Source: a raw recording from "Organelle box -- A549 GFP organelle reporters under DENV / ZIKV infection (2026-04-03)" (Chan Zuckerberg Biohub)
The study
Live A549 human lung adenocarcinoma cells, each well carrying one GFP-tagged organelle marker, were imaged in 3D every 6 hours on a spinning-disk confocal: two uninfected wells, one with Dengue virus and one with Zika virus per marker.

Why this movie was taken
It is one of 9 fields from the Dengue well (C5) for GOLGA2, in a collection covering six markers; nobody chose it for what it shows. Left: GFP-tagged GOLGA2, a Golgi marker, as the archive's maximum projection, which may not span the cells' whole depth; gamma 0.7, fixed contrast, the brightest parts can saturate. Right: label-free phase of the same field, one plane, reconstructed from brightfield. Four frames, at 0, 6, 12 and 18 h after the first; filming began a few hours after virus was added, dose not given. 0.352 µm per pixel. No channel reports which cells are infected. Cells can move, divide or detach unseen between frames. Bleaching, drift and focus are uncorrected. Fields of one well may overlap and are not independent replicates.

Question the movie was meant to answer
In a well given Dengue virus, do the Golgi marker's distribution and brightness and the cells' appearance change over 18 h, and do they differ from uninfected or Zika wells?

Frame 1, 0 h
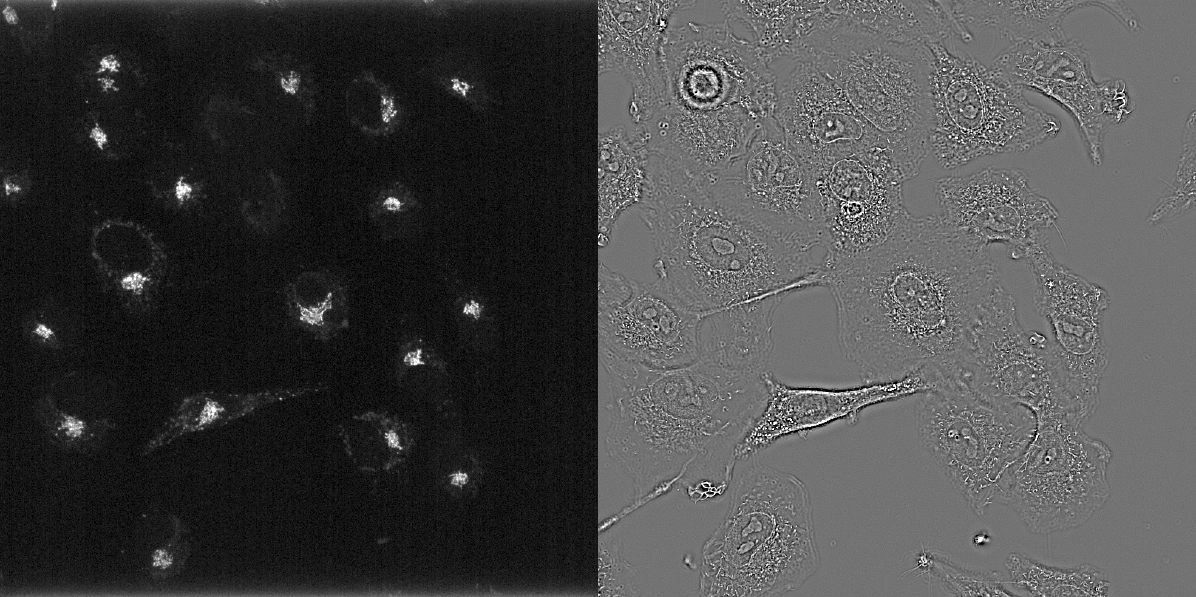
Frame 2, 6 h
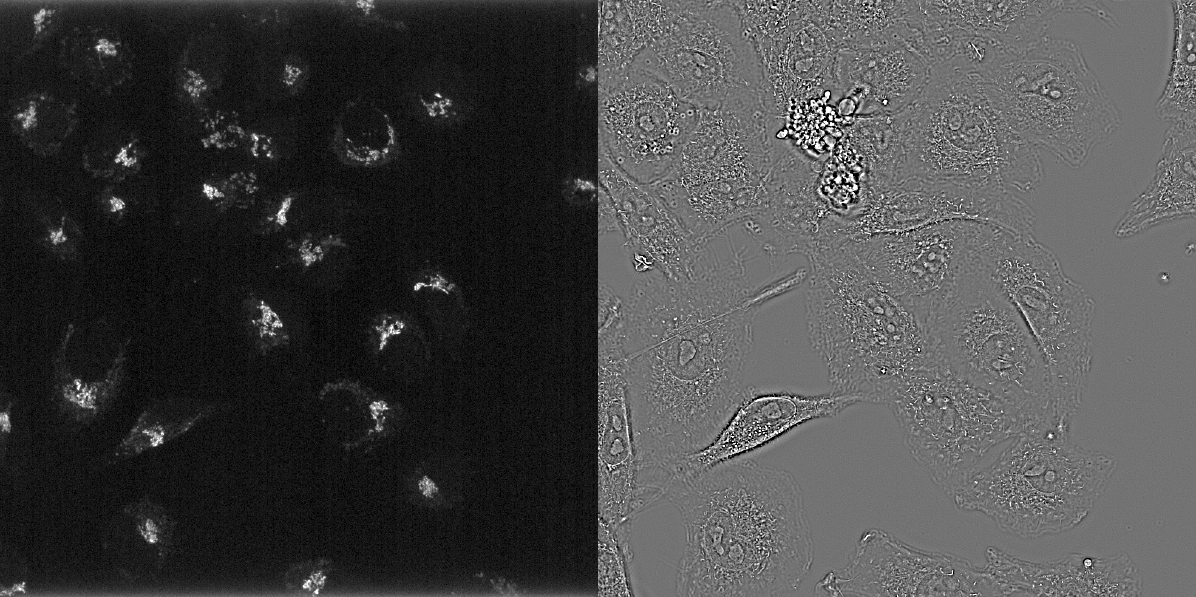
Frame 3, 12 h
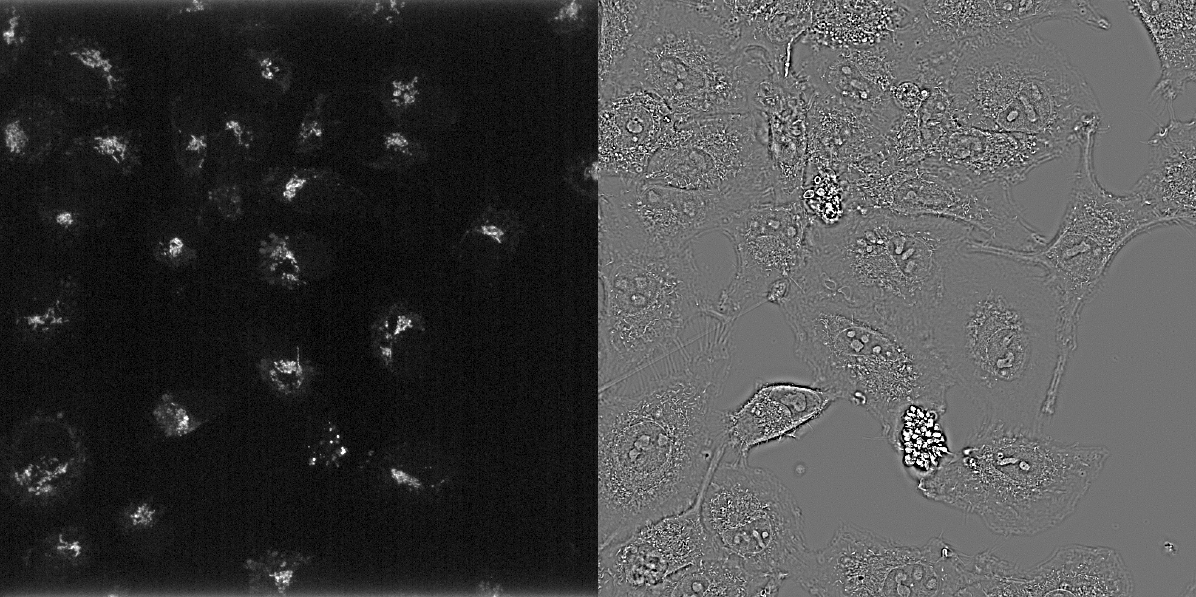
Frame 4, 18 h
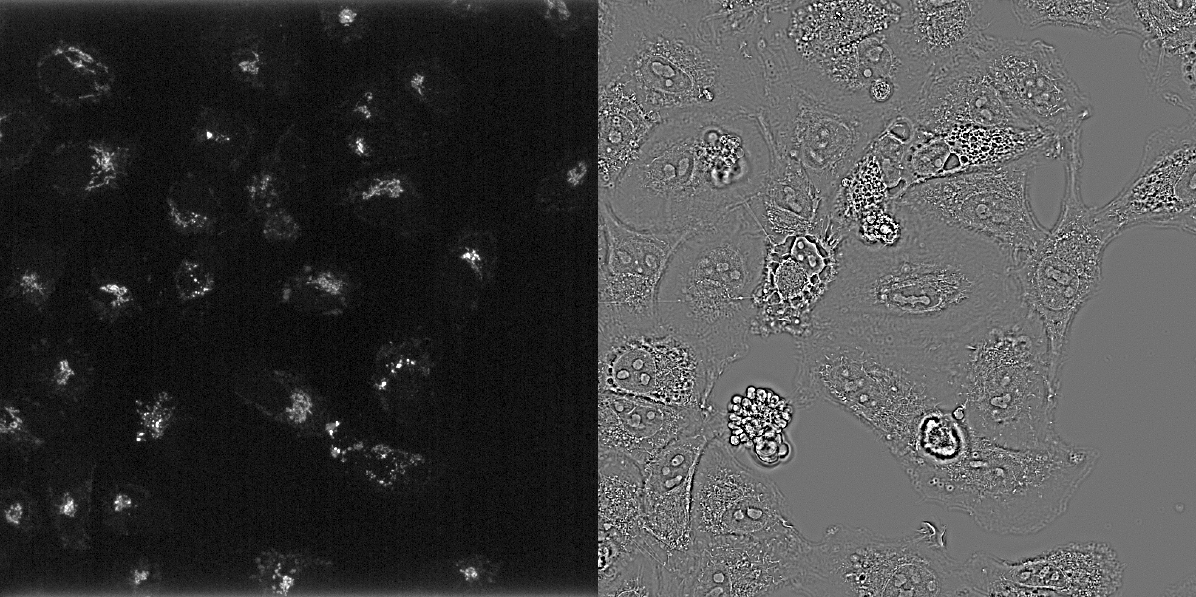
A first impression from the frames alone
The two cells lacking a clear Golgi patch at 0 h may be the two that die by 6 h. At 0 h only two well-placed cells show a faint perinuclear GOLGA2 haze without a compact patch. At 6 h the first two dying bodies, with scattered GOLGA2 clumps, lie close to those positions, allowing for modest cell movement. If these are the same cells, loss of the concentrated Golgi signal came before visible blebbing, and diffuse GOLGA2 could be an early sign of a cell about to die. In other systems caspases and some stress pathways disperse golgins early. The clumps at 6 h would then look brighter because rounding concentrates the material. Low expression or a Golgi outside the projected depth could also explain the haze, and the match across a 6 h gap is not proven.

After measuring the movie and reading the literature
Faint Golgi label before death: not settled
Two cells with a faint Golgi label may be the two that died six hours later, but about eight similarly faint cells in one uninfected and one Zika-virus field showed no visible death in 18 hours, so a faint label alone does not announce death, and whether it does so in Dengue wells is undecided.

The tests that would decide this claim cannot be run here: no z-stack, no short-interval tracking, no death or infection reporter, and no second Golgi marker.

What is seen: two adjacent flat cells at 0 h have only a faint ring of GOLGA2-GFP around the nucleus, their brightest pixels 6 to 10 times dimmer than in three neighbours. At 6 h two blebbed bodies lie at nearly the same places and the haze cells are the nearest candidates with or without a rough drift correction. It is likely, not proven, that they are the same cells. Local drift estimates disagree, compact-Golgi cells appear nearby without clear precursors, and the upper body holds 2.2 times its supposed parent's GFP.

Does haze foretell death? Not on its own: about eight haze cells, four in one uninfected field and about four in one Zika field, are followed as groups to 18 h without a blebbed body among them (0 of about 8). But the uninfected field has just one body, so this says little about risk where many cells die. Looking backward from 31 new bodies in six movies, 20 had no haze cell in the neighbourhood one frame earlier, so haze visible at 6 h spacing is not required. Eleven did, all in Dengue fields: two here, eight in DENV_1, one in DENV_3. In DENV_1 a group of about seven haze cells lies where four to five bodies stand by 12 h, but cells there cannot be tracked. My first sample omitted these and made the case look more negative than it is.

Explanation: a standing low-reporter or autofluorescent subpopulation is most likely (about 60%, inferred), because the same haze at the same or higher GFP occurs without infection. Whether it is more vulnerable in Dengue is open. That golgin loss causes or marks early death is untested; no movie shows a compact Golgi turning to haze before blebbing.

Processing: the maximum projection may have left a Golgi out of range at 0 h, or laid neighbours' Golgi over the bodies at 6 h, so it could produce both the haze and the clumps. Gamma makes haze more visible; sums were taken after undoing it. Saturation cannot make haze. The phase panel is one plane. All Dengue fields are from one well and may overlap.

The record reports no results and no source paper was found. The nearest paper, PMC8648732, already reports diffuse GM130 in Dengue and Zika infection; Golgi disruption before death (PMC4635215) and GM130 loss with viral apoptosis (PMC6992570) are also in print. Only a per-cell prediction of death would be new, and it is not shown.

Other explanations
1. Golgin loss or dispersal as an early step to death in Dengue, about 15%. For: position of the 2 main bodies; DENV_1 group of about 7 haze cells at 0 h, with 4-5 bodies in the same area by 12 h; diffuse GM130 is known in Dengue. Against: haze cells without death outside Dengue; GFP does not fall towards death; no movie shows a compact cell turning to haze and then dying; haze was already there at the first frame. 
2. Wrong match, haze cells moved or regained a patch, about 15%. For: 2.2-fold GFP of the upper body and unaccounted compact cells. Weakened: bodies in DENV_1's haze area are also punctate (p99 205-380), so bright puncta do not rule out a haze parent. 
3. Golgi outside the projected depth, about 5%. Needs the z-stack. Against: flat neighbours in range, ring-like texture. 
4. Vulnerable subpopulation without Golgi change (for example low-reporter cells more easily infected): not separable from the leading account, included in it.

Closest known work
PMC8648732 (passages opened), nearest: Dengue and Zika change GM130 staining to an expanded, fuzzy pattern in BHK-21 and Vero E6; NS1 alone gives diffuse GM130. Same: flaviviruses, GM130, diffuse signal. Differs: 48 h infections, antibody staining, no per-cell death outcome. Left as new only if shown: diffuse GOLGA2 in a living cell predicting death in the next hours. 
PMC4635215 (passages opened): review; golgins cleaved by caspase-2, Golgi disruption mostly before cell death in neurons. Same: proposed order. Differs: no virus, no GOLGA2-GFP. 
PMC6992570 (passages opened): HSV-1 lowers GM130, fragments the Golgi, with apoptosis; GM130 knockdown alone triggers apoptosis. Differs: herpesvirus, mouse endothelium, population assays. 
PMC12724717 (not opened, search abstract only): variable GFP reporter expression; a loose lead.

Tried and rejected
My first backward sample left out the two main bodies and DENV_1's haze-area bodies and so was biased; I first read it as 14 of 15 without haze, but a DENV_1 window also contains haze, so it is 13 of 15. The further 20 windows in a check had 4 likely remnants of earlier bodies (main 345,440 and 270,200; DENV_3 325,235 and 270,490), leaving 16 new ones, 9 with haze. The earlier conclusion that haze does not foretell death was withdrawn. Bodies were chosen and scored by eye, not exhaustively or blind, and a window shows neighbourhood, not parentage; neighbouring bodies can count the same haze cells repeatedly. Automatic haze and body detection merged cells, missed others, flagged living cells as bodies, and its output was cut off. Block drift failed. Tests the claim needs and I could not run: z-stack, short-interval tracking, caspase or infection reporter, second Golgi marker, per-cell hazard comparison. Four listed movies were not opened, including the UN1 well.

